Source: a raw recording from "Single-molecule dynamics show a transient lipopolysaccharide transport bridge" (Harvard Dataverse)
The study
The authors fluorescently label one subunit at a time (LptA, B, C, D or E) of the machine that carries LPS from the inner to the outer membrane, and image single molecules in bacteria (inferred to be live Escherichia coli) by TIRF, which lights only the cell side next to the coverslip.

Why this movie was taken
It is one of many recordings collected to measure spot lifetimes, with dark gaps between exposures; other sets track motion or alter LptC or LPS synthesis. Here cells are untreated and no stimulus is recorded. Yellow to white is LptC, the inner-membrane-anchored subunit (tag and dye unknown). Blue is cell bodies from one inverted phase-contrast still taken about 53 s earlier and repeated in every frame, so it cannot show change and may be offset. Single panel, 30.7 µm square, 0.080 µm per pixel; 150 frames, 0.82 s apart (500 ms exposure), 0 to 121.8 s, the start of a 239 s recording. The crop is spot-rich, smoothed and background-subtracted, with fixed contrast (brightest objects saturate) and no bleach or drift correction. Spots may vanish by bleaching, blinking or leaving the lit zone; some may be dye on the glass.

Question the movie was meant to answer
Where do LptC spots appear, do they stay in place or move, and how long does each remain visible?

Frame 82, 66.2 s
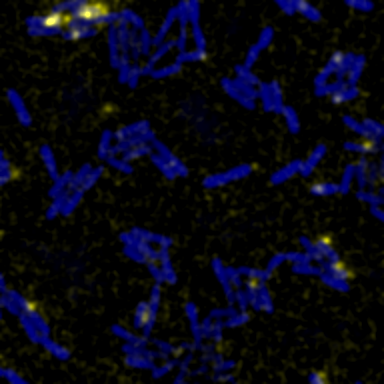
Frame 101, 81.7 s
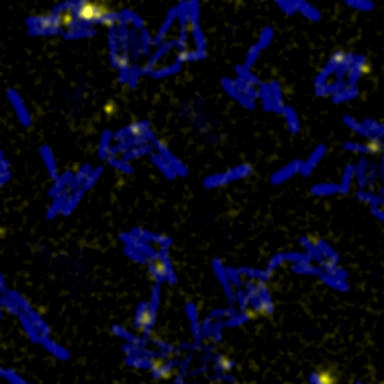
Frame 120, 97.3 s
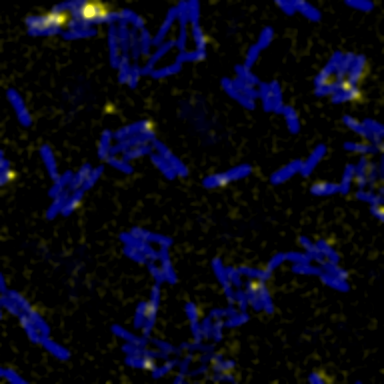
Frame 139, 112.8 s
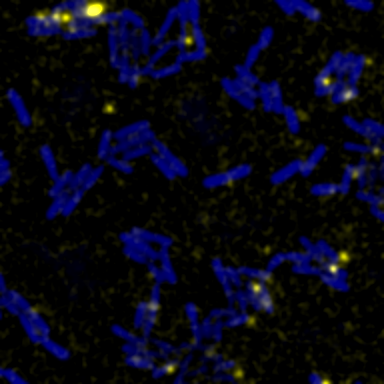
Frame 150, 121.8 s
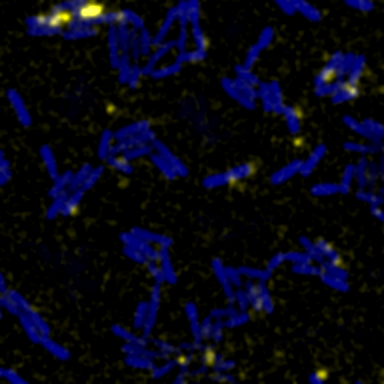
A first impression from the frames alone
A second LptC signal appears first on one side of a held LptC and then on the other, while the held one does not move. Frames: one spot keeps its site through 111.2, 112.8 and 114.4 s. A second compact spot lies roughly 1.3 µm to one side of it at 111.2 s, spreads to haze by 112.8 s, and by 114.4 s a compact spot lies roughly 1.3 µm to the other side, nearer the junction. Notes 15 and 16 follow the held spot but not this exchange of sides. Inference: free LptC may pass through the membrane around a bridge-held LptC without joining or displacing it, giving an internal comparison of both states in the same place and light. Two unrelated molecules, or molecules in two adjoining rods, are an equally good explanation.

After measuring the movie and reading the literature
Side-swap around a held spot looks coincidental
A labelled LptC signal that seemed to swap sides of a stationary spot is better read as separate molecules, since both sides are lit together in two clear frames and a third weak one, and the two sides probably belong to neighbouring bacteria.

No test here can follow a molecule directly: there is no membrane marker, and frames are 0.82 s apart. One measurement also goes against full independence: holds with both flanks lit at once are rarer than time-shifted chance, 168 against 194.8 +/- 7.1 of 471 holds in six movies, with the deficit in three of them. I cannot say whether biology, cell movement or detection causes that.

The proposal was that a free LptC slid past an LptC held in a transport bridge. In frames 137, 139 and 141 the picture fits: a held spot steady in frames 136-144, a compact spot 1.27 µm to one side, then one 1.34 µm to the other.

The intervening frames do not show a clean replacement. Both sides are lit in 3 of the 9 held frames: 139, 140 and 142. Frame 139 is weak and frame 141 just misses the threshold. Spill from the held spot does not account for it. The first reader named this outcome as a refutation. It is not complete alone, because a second molecule could remain while one moves.

The cells add to the case. The phase still is offset from the fluorescence by about 6 px. After correction, with the offset resampled over the field, a dark gap separates the held spot from the upper one in 994 of 1000 resamples, while held and lower positions lie on an unbroken rod in 1000 of 1000. The upper spot then moves along the horizontal rod. This assumes one rigid offset; small windows gave unstable offsets.

Side-swaps are not special. Over six LptC movies, 150 of 471 holds show one, against 151.5 +/- 7.3 by time-shifted chance. One movie alone was high at one setting (28 against 22.2, p 0.02, uncorrected). At the two sites here, both are lit in 7 of 150 frames, with 6.2 expected.

What is seen: coexistence of flanks and, by registration, probable separate rods, for this one event. What is untested: molecular identity, cause, and bridge binding of the held spot. I make no claim about LptC in general.

Excerpting could produce the impression: the sheets skipped frames 138 and 140, and the fixed contrast makes haze look absent beside saturated spots. Smoothing, TIRF projection and a still phase image can also merge or misplace neighbours.

The source paper could not be opened. The nearest paper opened, PMC5147803, tracks other E. coli envelope proteins. Nothing new remains.

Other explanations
(a) One free LptC passing a held LptC, the proposed reading: about 3%. For: order of the flanks and similar distances. Against: lower signal persists, dark gap in 994 of 1000 resamples, about 2.3 µm from the frame-138 to the frame-140 position.

(b) One of several lower-rod molecules moved to the upper site and another stayed: about 4%. For: frame 137 is bright (fitted volume about 20,000 against 8,400 in frame 138), compatible with two molecules; coexistence cannot exclude it. Against: gap between rods and motion along the horizontal rod.

(c) Focus, drift or display change making the signals: about 3%. Against: held spot steady in place and brightness, drift at most about 0.5 px per axis.

Untested in all: whether the held spot is in a bridge, otherwise immobile, or stuck dye.

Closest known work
Nearest opened: PMC5147803 (passages), single-molecule tracking of TonB and FepA in E. coli. Same: single envelope proteins in E. coli, blurring by exposure time considered. Differs: other proteins; finds confined motion (TonB about 0.27 µm radius); no pass-by event found in the passages read. Nothing is left as new here once the pass-by reading fails.

PMC10842706: the source, not opened.
PMC11458178 and PMC12498426: passages opened; cite the source, in vitro LptB2FG/LptC work, no cell tracking in the passages read.
PMC13742822 and PMC12738788: opened, nothing relevant found.
PMC8120034: opening only, mobility fractions of bacterial SRP components.

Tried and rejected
Off-cell spot as drift marker: too faint to fit; replaced by whole-field drift. ROI cross-correlations: no anticorrelation at the lags tested for the three event sites; lower-upper peak 0.38 includes this event. Local registration: unstable.

My earlier '66% of 5-frame windows' figure is withdrawn as evidence: its top-30% threshold alone would give about 83% for independent frames. Replacement: lower site above background in 31 of 150 frames, 19 of 123 outside frames 124-150, and in 55% of 5-frame windows.

First side-swap counts used a filter with a dark ring that could hide flanks. Repeated without the ring: swap counts still at chance pooled; co-presence deficit remained. The detector flags this event in both, so it can see the case.

